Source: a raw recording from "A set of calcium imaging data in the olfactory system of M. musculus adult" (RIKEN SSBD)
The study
In vivo two-photon GCaMP imaging at several levels of the adult mouse olfactory system, comparing activity during nasal airflow (natural breathing, artificial sniffing or continuous flow) and during odors at several dilutions.

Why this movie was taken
It is one of a series with amyl acetate/valeraldehyde mixtures under periodic or continuous airflow. This file is labelled 'VALaa' 1:100000, continuous airflow (no sniff pulses; the odor itself may be pulsed). Odor, dilution and airflow are inferred from the label; mixture proportions and GCaMP variant are unknown. The signal is thought to come from mitral/tufted cells (dendrites in glomeruli, inferred). Both panels show the same 509 x 24 µm strip, 0.66 µm per pixel. Top: fluorescence, gray, fixed contrast, lightly smoothed. Bottom: dF/F against the mean of 41-46 s, 4 µm blur: black no change, red +30%, yellow +80%, white +150% or more, blue -25%, cyan -50%. 188 frames, 0.106 s apart, each the mean of 3 scans, cover 41.0-60.8 s of a 315 s recording. Stimulus times were not recorded; the first of six presentations is inferred to start at about 48 s from other trials. No motion or bleaching correction, so movement and drift can appear as dF/F. The recording was not chosen for its content and may be uneventful.

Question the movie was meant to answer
Does fluorescence in the strip change around the inferred odor time under continuous airflow, and if so where, when and in which direction?

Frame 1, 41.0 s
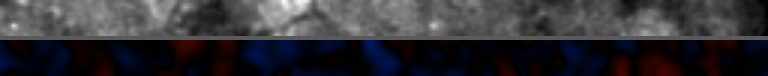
The strip probably crosses several glomeruli of the olfactory bulb, where sensory axons expressing the same odorant receptor converge and release glutamate onto mitral and tufted cell dendrites. Excitation lets calcium into those dendrites and GCaMP brightens, while periglomerular and short-axon interneurons can restrain them. In other work, each inhalation drives these cells rhythmically, partly because many sensory neurons also respond to airflow pressure. Continuous flow should remove that pulsing, so the experiment asks what a dilute valeraldehyde/amyl acetate odor does when no sniff packages it: it may excite some glomeruli, inhibit others, or leave the strip unchanged.

For now the cells appear to be at rest, about 7 s before the inferred odor. The resting GCaMP signal shows fairly continuous neuropil, brighter in places and broken by dark gaps and a thin branching dark line that are probably blood vessels or unlabelled tissue; a few bright points could be small somata or dendrites cut across. Relative to the 41-46 s mean, only weak, scattered patches lie above or below baseline, and no glomerulus-sized domain stands out. Spontaneous activity could produce such patches, but so could photon noise or slight tissue movement, and one frame cannot separate them.

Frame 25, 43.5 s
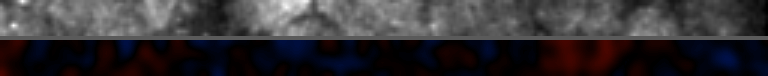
The mitral/tufted dendrites remain in an unsettled baseline state, with no sustained excitation or inhibition some 4-5 s before the inferred odor, but one small spot fires on its own. At the dim end of the strip a core about 20 µm wide rises to about +20% at 42.0 s and fades by about 42.5 s. It is smaller than a glomerulus, so one cell body or a few tuft branches probably received a burst of glutamate, or fired, without odor.

Elsewhere fluorescence fluctuates in broader, weaker patches. The bright neuropil beside the branching dark line is slightly above its mean at 41.8 s, below at 42.3 s, above again at 42.7 s and near the mean by 43.5 s, while a dimmer neuropil region farther along is weakly raised at 41.4 s and again at 43.5 s. Because these do not rise and fall together, they could reflect spontaneous input shared by dendrites within a glomerulus, but quick reversals of sign, fast for typical GCaMP decay, also fit slight focal movement or noise. Odor responses will need to be larger, wider or more lasting than this.

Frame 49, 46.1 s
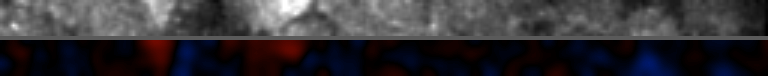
The mitral/tufted dendrites are still fluctuating around rest, about 2 s before the inferred odor, and none has settled into lasting excitation or inhibition. The neuropil bordering the wide dark gap shows this best: it dips at 44.4 s, rises to roughly +15% at 44.8 s, falls back by 45.2-45.7 s and is up again, by about as much, at 46.1 s. The bright neuropil across the gap, beside the branching dark line, is also raised at 46.1 s but was slightly below its mean at 44.8 s, so the two regions do not share a consistent drive. The dim region that was raised at 43.5 s has dropped below its mean by 44.8 s, and the small core at the dim end that fired at 42.0 s brightens again, more weakly, at 45.6 s.

Separate glomeruli with their own spontaneous bursts of glutamate input could behave this way. However, at 46.1 s the signal rises on one side of the gap's border and falls on the other, which slight tissue movement could also produce. A brief rise of about 15% here would therefore be weak evidence of an odor response.

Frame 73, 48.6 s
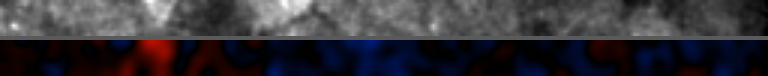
The mitral/tufted dendrites bordering the wide dark gap have just brightened to about +20-25%, roughly half a second after the inferred odor onset. This could be the first calcium entry driven by odor-evoked glutamate, but it cannot yet be called a response. It is already larger than the rises of about 15% in the same neuropil at 44.8 and 46.1 s, before any expected odor, and it follows a spell near or slightly below the mean from 46.5 to 48.2 s. Unlike at 46.1 s, no clear fall appears on the gap side of its border, and a sideways shift of a micrometre would change this neuropil far less; a spontaneous burst is the main alternative.

The other regions show no common drive. Much of the strip dips weakly at 46.5-46.9 s, and the neuropil beyond the branching dark line goes from below its mean to above it at 47.4 s, then below again by 48.6 s. A dilute odor without sniff pulses may recruit receptors slowly, so persistence near the gap is the useful test.

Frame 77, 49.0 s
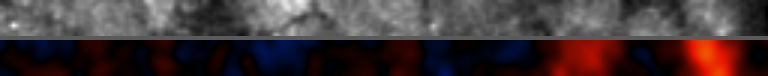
Two separate groups of mitral/tufted dendrites at the dim end of the strip are now being excited, about 1 s after the inferred odor onset. The outermost group is weakly raised at 48.9 s and reaches about +45% at 49.0 s, while the other jumps from near baseline to about +20% in that last 0.1 s. The active domains span roughly 30 and 40 µm, plausible for a strip cutting through glomeruli, which are typically just under 80 µm across in the adult mouse [PMC12686850], and the neuropil between them stays near its mean. Simple tissue movement is therefore a poor explanation: the domains brighten in the fluorescence itself while neighbouring landmarks hold their place.

Odor-activated sensory axons probably release glutamate onto these tufts, with only some receptor types sensitive enough to this dilution. A spontaneous burst remains possible until the rise persists or recurs.

The dendrites bordering the wide dark gap peaked near +30% at 48.7 s, stayed raised until 48.9 s and are now fading. This was about twice their pre-odor rises, but it began before the two domains fired and is already ending, so it looks more like a spontaneous event than a sustained response.

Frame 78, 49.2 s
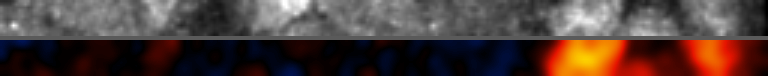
The excitation of the mitral/tufted dendrites is strengthening and is now well beyond the earlier flicker, so an odor response is becoming the best explanation. The inner of the two active domains, which started later, has climbed from about +20% to nearly +75% within roughly 0.1 s and has overtaken the outermost one, which is near +50%. Such a steep rise probably reflects many tuft dendrites being depolarized together by glutamate from converging sensory axons, with electrical coupling helping to synchronize them. The different time courses suggest separately driven glomeruli; the outer one may have weaker input or earlier local inhibition, but neither can be seen here.

The neuropil between them, near its mean at 49.0 s, is now raised to about +30% in part. It could be a third, weakly recruited glomerulus, or light and processes from its neighbours. The rest of the strip stays close to baseline, which argues against a general focus shift and shows selective recruitment, without clear inhibition elsewhere.

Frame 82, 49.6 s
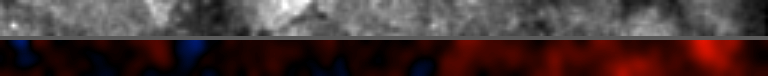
The excitation is ending almost as quickly as it began, and the neighbouring dendritic domains are switching off at different rates. The inner domain peaks near +90% at 49.3 s, then falls to roughly +10-15% by 49.6 s. The outermost stays near +55-60% until 49.4 s and is still about +30%. Calcium entry into the inner tufts has probably stopped abruptly and calcium is being cleared; weaker glutamate release or GABA from periglomerular cells could end it, but neither is visible. This decay also suggests a fast GCaMP variant.

The dendrites between them reach about +45% at 49.3 s and lose their signal more gradually than their stronger neighbour. Together with their own rounded outline, this favours a third glomerulus over spilled light. The bright neuropil beside the branching dark line also rises, to about +20% at 49.4 s, before easing off: probably a weaker, slightly later recruited glomerulus.

In companion trials with the same odor pair, the same domains first fire within about 0.3 s of this time, so odor drive is much likelier than a chance burst. Why it is so short despite continuous airflow is open: an odor-onset transient and a rhythmic input both fit. The adjoining dim neuropil is weakly raised from 49.5 s, only just above the flicker.

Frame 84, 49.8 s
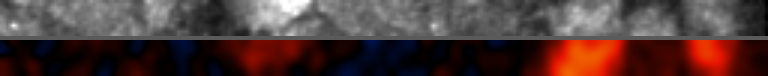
The inner tuft domain is firing a second burst, so the decline at 49.6 s was a pause, not the end of the excitation. Its mitral/tufted dendrites are still only about +8% on average at 49.7 s, then jump to about +50% at their peak in a single 0.1 s step, roughly 0.7-0.8 s after their first rise. The outermost domain, which had never fully recovered, climbs in the same step from about +20% to +40%. This shared timing suggests common drive, probably renewed glutamate release from odor-activated axons, though local circuits could also synchronize them.

The dendrites between them stop fading and hold near +10%, so they hardly follow their neighbours. This further weakens spilled light or a focus shift as the cause of their earlier rise. The bright neuropil beside the branching dark line joins the second burst, rising again to nearly +20%, so the odor probably drives it too.

Recurrence argues against a single odor-onset transient. Repeated bursts under continuous flow could reflect odor pulsing or bursting within the glomeruli. Residual breathing is a weaker candidate: the neuropil beyond the branching line follows every sniff pulse in companion periodic-airflow trials but showed no such rhythm before the odor here. Two events do not establish a rhythm.

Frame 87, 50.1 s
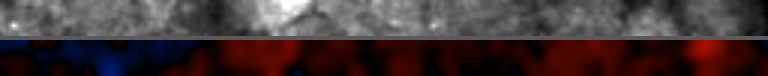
The second burst has already ended: the inner mitral/tufted domain peaks near +60% at 49.9 s, then drops to about +30% at 50.0 s and +10% at 50.1 s. It is weaker than the first burst, perhaps because receptors or axon terminals have adapted or local inhibition has built up. The outermost domain peaks with it near +55%, almost as high as before, but again recovers more slowly, remaining at +20-25% in its brightest part. This repeated difference in decay suggests longer-lasting input or slower calcium clearance there.

The peaks are about 0.6 s apart. The companion continuous-airflow trial also gives two bursts about 0.6 s apart at nearly the same times, so the spacing probably belongs to the odor response or to odor delivery rather than to free-running breathing, whose phase should vary between trials. The domain between the two stays only weakly raised.

The bright neuropil beside the branching dark line is raised again, averaging about +10% from 49.8 to 50.1 s with peaks just above +20%. This is more than twice its largest pre-odor average, so a further glomerulus is probably excited, weakly and for longer than the inner one's bursts. The far end stays near baseline.

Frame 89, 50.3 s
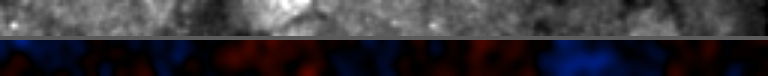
The inner mitral/tufted domain has gone from excited to below its resting mean, while the outermost domain has simply returned close to baseline. The inner tufts, still about +10% at 50.1 s, dip in part of their width at 50.2 s and across most of it at 50.3 s, to roughly -10 to -15%, and their neuropil is dimmer in the fluorescence itself. Because resting calcium includes spontaneous input, such a dip could mean that glutamate release has paused or that interneurons recruited by the burst now suppress the tufts.

It is the strip's most coherent dip now, but it has lasted only about 0.2 s and is not far above the flicker, so a focus change remains possible. The outermost dendrites fall from +20-25% to about +5% without a clear undershoot, again recovering in their own way. The domain between them is near its mean or slightly below.

If the 0.6 s interval reflects a rhythm, another burst should begin soon.

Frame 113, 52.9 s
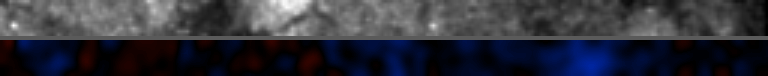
The mitral/tufted dendrites at the dim end have stopped firing, and the expected third burst does not come: neither active domain shows another burst between 50.3 and 52.9 s. A sustained 0.6 s rhythm is therefore excluded. Odor drive has probably ended or adapted.

Instead, the inner tufts enter a shallow depression. They are lowest at 50.4-50.6 s, about 9% below their mean on average and some 13% in the deepest part, stay a few per cent below it until about 52.1 s, rise briefly above it at 52.3 s and are back to about 9% below at 52.9 s. The same domain dips after its burst in all three companion trials while its neighbours dip less, so this is probably a real after-effect of the excitation rather than a focus shift. Reduced glutamate release from adapted axons or interneuron inhibition could cause it; in other work, suppressed calcium in these cells was nearly always accompanied by a drop in glutamate [PMC8059884].

The neuropil beyond the branching dark line is patchily raised, by up to about +15%, at 50.7-51.4 s, then back near baseline by 52.0 s. This could be weak, delayed excitation, but on average it stays within the pre-odor flicker.

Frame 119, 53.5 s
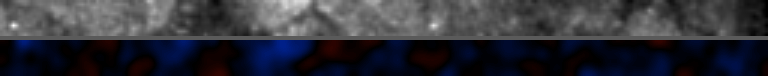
The inner mitral/tufted domain comes out of its dip without firing: its dendrites stay about 10% below their mean through 53.0 s, some 15% in the deepest part, recover most of the way by 53.1-53.2 s and are near the mean from 53.3 to 53.5 s. The outermost domain and the dendrites between them stay near baseline. A brief pause in tonic glutamate release, or a passing bout of interneuron inhibition, could lower and then restore resting calcium like this. The neighbouring neuropil does not dip as deeply, so a whole-field focus shift is unlikely, though local movement is not excluded. No rebound burst follows, so nothing here suggests that inhibition is pacing the excitation.

The bright neuropil between the wide gap and the branching dark line is near or just above its mean at 53.1-53.3 s, then about 6% below it at 53.5 s, a reversal like those seen before the inferred odor. About 5.5 s after that onset, no domain shows lasting excitation; the inner domain's intermittent, fading depression is the only after-effect.

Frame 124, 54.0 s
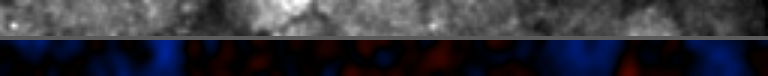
The two mitral/tufted domains that burst after the inferred odor onset are now both below their resting mean, with no new excitation. The inner tufts start to dip at 53.7-53.8 s and are roughly 5-7% down by 53.9-54.0 s; the outermost are weakly lowered from 53.6 s and reach a similar level, with about 10% in the deepest part of each. The rounded domain between them stays near its mean, as it nearly did during the second burst, so a uniform focus shift is unlikely. Tonic glutamate release onto both may have weakened together, or interneurons may be restraining both, but the dip is small and brief. If it lasts, it would suggest shared suppression.

Beyond the branching dark line, the neuropil is weakly raised from 53.6 s, reaches about +12% in its brightest part at 53.9 s and is back near its mean at 54.0 s. The bright neuropil on the other side recovers from its dip by 53.7 s. Both resemble the earlier flicker; a new dip beside the wide gap, about 11% below the mean, is slightly deeper than any there before.

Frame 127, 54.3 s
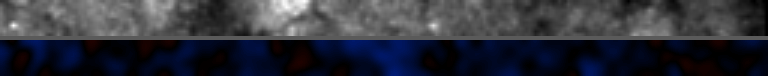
The paired dip in the two domains that burst earlier has ended without any new firing, so it does not develop into lasting shared suppression. The inner mitral/tufted dendrites recover first, still about 5% below their mean at 54.1 s and close to it by 54.2 s. The outermost stay lowered through 54.2 s and return near the mean by 54.3 s. Their separate recoveries suggest that tonic glutamate input or interneuron inhibition relaxes independently in each glomerulus, although changes this small could also be noise or local movement. The rounded domain between them rises no more than about 8%, at 54.1 s, within its flicker.

The neuropil beyond the branching dark line, raised at 53.9 s, is now about 5% below its mean, and much of the strip is slightly lowered with it. Such a weak, widespread dip fits a small focus shift or drift better than selective inhibition. About 6 s after the inferred onset, the excitation near 49-50 s remains the only clear response.

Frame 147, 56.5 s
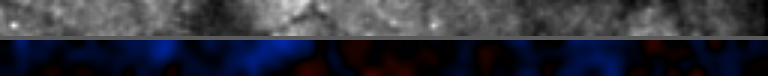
The mitral/tufted dendrites stay near rest, and no glomerulus-sized domain is excited beyond the flicker. The inner domain that fired the two bursts again drifts below its mean, from weakly lowered at 55.1 s to about 9% down at 55.6 s. It then rises to about +5% at 56.2-56.3 s, with just over +10% in its brightest part, and is lowered again at 56.5 s. Fluctuating tonic glutamate input or interneuron inhibition could produce this. At 56.2 s the rest of the strip is slightly raised too, but at 56.3 s the rise is largely confined to the inner domain, so focus alone does not explain it. It is too small to count as a third burst.

The bright neuropil between the gap and the branching dark line is mostly a few per cent lowered from 54.6 s, recovers at 56.2-56.3 s and drops to about 7% below its mean at 56.5 s, twice that in its deepest part. That could be weak suppression of its dendrites, but the interruption and its vessel-like border also suit slow drift. The rounded domain is slightly low and the outermost stays near baseline.

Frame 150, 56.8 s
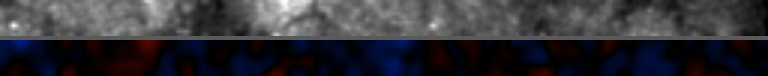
The mitral/tufted dendrites stay at rest, and the possible suppression beside the branching dark line is lifting. The bright neuropil there is still about 7% below its mean at 56.6 s, with nearly twice that in its deepest part, roughly halfway back by 56.7 s and close to the mean by 56.8 s. Recovery within about 0.2 s argues against slow drift as the cause of this dip; a brief loss of tonic glutamate input, passing interneuron inhibition or a small focal movement would fit better.

The inner domain likewise returns from its dip to near its mean by 56.7 s without firing, while the rounded domain beside it becomes slightly lowered. Across the wide gap, the neuropil recovers to its mean, with only small patches near +10%, at 56.7-56.8 s. These small changes show no common drive, and nothing resembles the bursts near 49-50 s.

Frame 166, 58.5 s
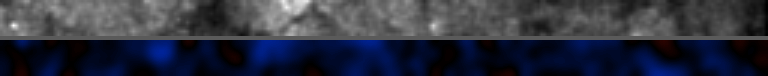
The mitral/tufted dendrites beyond the branching dark line show a weak rise that fades without becoming a burst. They are partly raised at 57.3 s. By 57.6 s the rise is spread thinly from the bright neuropil almost to the inner domain, and at 57.9-58.0 s it is strongest in about 60-70 µm of dim neuropil just before the inner domain, averaging about +7% with peaks near +18%. It is gone by 58.2 s. One glomerulus receiving a little spontaneous glutamate could produce this, but the rise is hardly larger than the pre-odor flicker there. The inner domain is lowered at 57.9 s, which argues against a uniform focus shift, though uneven tissue movement could still explain both.

The bright neuropil beside the gap goes from partly raised at 57.6 s to about 6-7% below its mean at 58.2-58.5 s. By then most of the strip is weakly lowered too, including areas that never burst, so slight defocus or bleaching is likelier than selective inhibition. The burst domains do not fire again.

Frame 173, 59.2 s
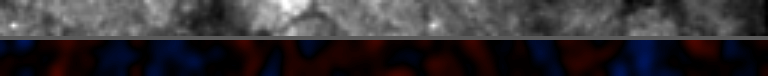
The mitral/tufted dendrites just beyond the branching dark line show a weak, brief rise: from below their mean until 58.7 s, they become patchily raised at 58.8 s, reach about +5% on average and +15% in the brightest part at 58.9-59.1 s, and have mostly faded by 59.2 s. The raised area is about 60-70 µm wide and ends sharply at the line, while the bright neuropil on the other side is about 8% below its mean at 59.0 s. It lies within the patch that follows every artificial sniff in companion periodic-airflow trials, so this is probably one airflow-sensitive glomerulus. Under continuous flow it may be receiving a little spontaneous or airflow-driven glutamate, but the rise is no larger than the pre-odor flicker, and uneven tissue movement is not excluded.

The inner burst domain is weakly raised at 58.7 s and again at 59.0-59.2 s, without firing as it did near 49-50 s; the outermost stays at or below baseline until about 59.1 s.

The widespread dip has largely lifted, including in the bright neuropil beside the gap by 59.2 s, so bleaching cannot explain it; a brief focus change or reduced tonic input could.

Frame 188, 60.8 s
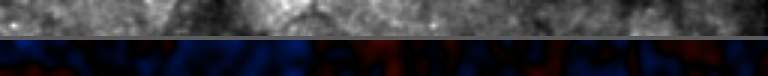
A small core in the outermost domain fires weakly again, while the two domains that burst near 49-50 s otherwise stay at rest. The core, about 20 µm wide, is at its mean until 59.6 s, rises to about +20% at 59.8 s and fades by about 60.2 s. It matches events in the same spot at 42.0 and 45.6 s, before any expected odor, in size, width and place, so it is probably spontaneous activity of one cell or a few tuft branches. The odor-time response was about three times larger, filled a wider domain and was centred some 10 µm away, so this event does not count against odor having caused that excitation.

The inner domain rises to about +6% on average at 60.5 s, with +13% in one part, and is near rest by 60.8 s. This equals its pre-odor flicker and is not a burst.

The bright neuropil beside the gap dips about 8% at 59.4 and 60.3 s, briefly recovering between, and is again low at 60.4-60.8 s. A similar late decline occurs there in the companion trials, so slow drift, bleaching or weak after-suppression could explain it; lasting inhibition is not shown.

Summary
In the olfactory bulb, sensory axons with the same receptor converge on a glomerulus and release glutamate onto mitral/tufted dendrites, while local interneurons restrain them; calcium entry brightens GCaMP. From 41 to 48.5 s the dendrites showed only patchy, unsynchronized fluctuations, up to about +20% locally, including two small spontaneous events (42.0 and 45.6 s) in a 20 µm core at the dim end. The neuropil bordering the gap rose to nearly +30% at 48.7 s and faded. At 48.9-49.0 s two domains at the dim end became excited. The inner one neared +90% at 49.3 s and the outermost nearly +60%, while a rounded domain between them reached about +45% and the bright neuropil beside the branching line about +20%. The inner, outermost and bright domains rose again at 49.8-49.9 s; the rounded one hardly followed. No third burst came. The inner domain then fell below its resting mean, by about 9% at 50.4-50.6 s, and stayed slightly low for most of the next 2-3 s. Later activity was within the flicker, apart from another spontaneous event in the small core (59.8 s).

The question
Yes. Fluorescence increases about 1 s after the inferred odor time in three neighbouring domains at the dim end, and weakly in the bright neuropil beside the branching line, for just over 1 s (49.0-50.1 s). The rest of the strip stays near baseline and the tissue moves sideways by half a micrometre or less, so movement is not the cause. Three companion trials with the same two odors, one under continuous and two under periodic airflow, excite the same domains from 48.7-49.4 s, so the odor is very probably the cause even though its onset was not recorded. The inner domain's decrease after the burst also recurs in all of them; it is shallow and fades over a few seconds. The neuropil that follows every sniff pulse in the periodic trials shows no such rhythm here, as expected if continuous flow removes sniff-driven pulsing.

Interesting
1. The inner and outermost domains burst twice, about 0.6 s apart, despite continuous airflow, and do so at nearly the same times in the other continuous-airflow trial. Odor pulsing or bursting within glomeruli could set this; residual breathing is less likely, since no such rhythm precedes the odor. Confidence is moderate that the pair repeats, low for its cause. Record odor concentration at the nose and respiration, and test other odor durations.

2. The outermost domain recovers more slowly than the inner one in both continuous-airflow trials, but not consistently under periodic airflow. It may receive longer-lasting input when no sniff clears the odor. Confidence is moderate for the difference, low for the cause. Image glutamate and calcium together over many trials with both airflows.

3. The inner domain is depressed after its bursts, most clearly for about 0.5 s. Reduced glutamate release or interneuron inhibition could explain this; elsewhere, suppressed calcium in these cells nearly always came with less glutamate [PMC8059884]. Confidence is good for the dip, low for the mechanism. Average it over the six presentations and blank trials, image glutamate, and silence periglomerular cells.

